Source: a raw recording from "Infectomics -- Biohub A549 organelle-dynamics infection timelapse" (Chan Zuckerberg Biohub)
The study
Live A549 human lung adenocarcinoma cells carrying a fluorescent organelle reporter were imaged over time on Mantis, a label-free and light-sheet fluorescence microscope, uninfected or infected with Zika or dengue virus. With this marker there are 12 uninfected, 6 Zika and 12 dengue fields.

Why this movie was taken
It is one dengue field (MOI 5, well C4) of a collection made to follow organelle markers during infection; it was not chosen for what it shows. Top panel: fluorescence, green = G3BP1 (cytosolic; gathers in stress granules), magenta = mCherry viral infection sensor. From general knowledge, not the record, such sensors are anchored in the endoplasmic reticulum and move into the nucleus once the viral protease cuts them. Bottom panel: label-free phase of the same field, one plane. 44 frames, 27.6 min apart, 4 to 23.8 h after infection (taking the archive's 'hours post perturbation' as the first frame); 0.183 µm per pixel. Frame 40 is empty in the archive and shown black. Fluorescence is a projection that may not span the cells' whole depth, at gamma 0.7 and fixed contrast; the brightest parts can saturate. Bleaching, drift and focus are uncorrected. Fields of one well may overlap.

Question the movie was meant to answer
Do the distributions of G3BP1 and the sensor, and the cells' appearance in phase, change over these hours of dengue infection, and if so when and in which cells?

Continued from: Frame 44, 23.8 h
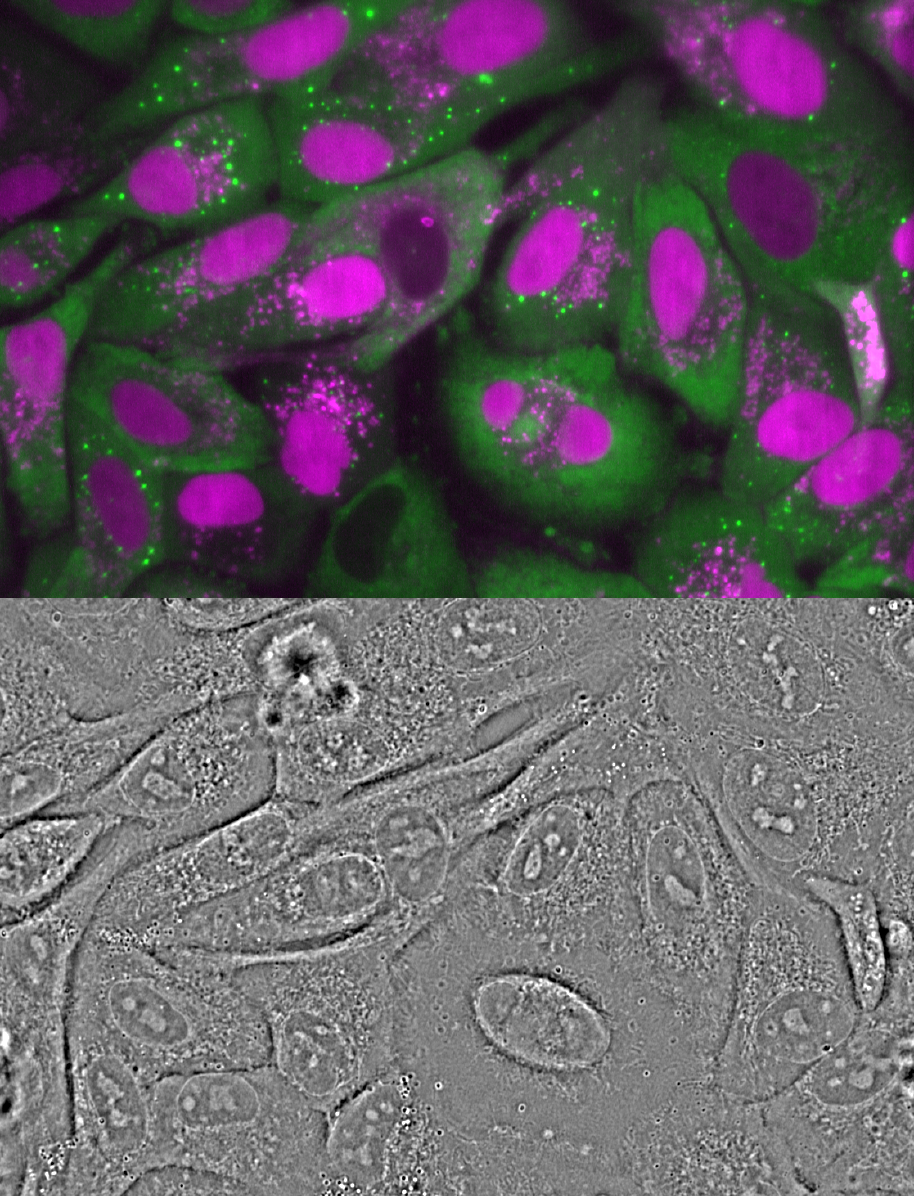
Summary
Dengue RNA is translated at the ER, where the viral protease should cut the ER-tethered sensor and send mCherry into the nucleus. Separately, G3BP1 condenses into stress granules when initiation is blocked, or into smaller RNase L-dependent bodies, which double-stranded RNA induces in A549 cells [PMC7008361].

From 4 to 7.7 h, G3BP1 was smooth and nuclear sensor stayed near a dim baseline while cells crawled and divided. Nuclear sensor rose from 8–9.5 h in the pair, the central cell and a neighbour, climbed steeply after 13 h, and by 20–24 h was strong in most cells. G3BP1 foci were faint at 10.9 h and clear by 11.4 h. In the broad cell about 18 formed by 12.3 h, dipped to 8 at 14.6 h, returned at 15.1 h and were nearly gone by 18.3 h. A metaphase daughter had foci at 16.0–17.8 h, none at 18.7–21.5 h and foci again from 22.4 h. Each cell therefore condenses and clears G3BP1 on its own schedule, although depth shifts can hide foci; whether translation stalls and recovers in step is untested.

The broad cell died by 19.2 h, probably by apoptosis. An edge cell that blebbed from 18.3 h probably died too. Most others kept intact nuclei, and divisions continued until at least 19.7 h.

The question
Largely answered. Both reporters redistribute. Sensor fills nuclei first in the pair, the central cell and a neighbour (8–10.9 h), then in most cells; compare 4.0, 15.5 and 23.8 h. Onset agrees with the 8 h reported for another ER-anchored dengue reporter [PMC9640912]. The undivided triangular cell's nucleus stays dark throughout. G3BP1 forms foci from about 11 h in a few cells, then in many, including sensor-dim ones (15.5, 20.1 and 23.8 h). Phase changes little beyond movement, division and rare deaths (20.1 h); the binucleate cell's doming also occurred at 4.5–10 h, before either reporter responded there.

Two uninfected fields show neither change: their nuclei stay dim and no foci build up over the same hours. A second dengue field of this well shows both changes, and a dengue field whose cells appear to lack the sensor still forms foci. Infection is therefore the likely cause of both, and imaging stress or the sensor itself is unlikely to be. Which individual cells are infected remains unproven without a viral stain, and onset times are approximate because imaging depth shifts.

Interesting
1. The triangular cell's dark nucleus carries a bright sensor body at its margin from the first frame, which later resolves as a ring (20.1 and 23.8 h). It predates any response, so it is not caused by protease activity. It may be a nuclear-envelope invagination lined with uncleaved, ER-tethered sensor. The dark nucleus is certain; the body's identity is a guess. Test with confocal sections, a lamin stain, and viral RNA and NS3 staining.

2. G3BP1 foci and nuclear sensor are only loosely coupled: sensor-dim cells carry foci, while the strongly sensor-filled central cell and pair initially lacked them. Even sisters differ: only one daughter of the 7.7 h division forms clear foci. Variable timing, viral suppression, or a mixture of stress granules and RNase L bodies could explain this. I am confident of the mismatch, not its cause. Test with single-cell tracking in volumes, dsRNA and phospho-eIF2α staining, and PKR or RNase L knockout.

3. The broad cell died after its foci had dipped, returned and faded, while neighbours with strong sensor survived. Failed recovery from the double-stranded RNA response might promote death. With one cell, this is only a lead. Test with a caspase reporter across many fields and PKR, RNase L or GADD34 perturbation.

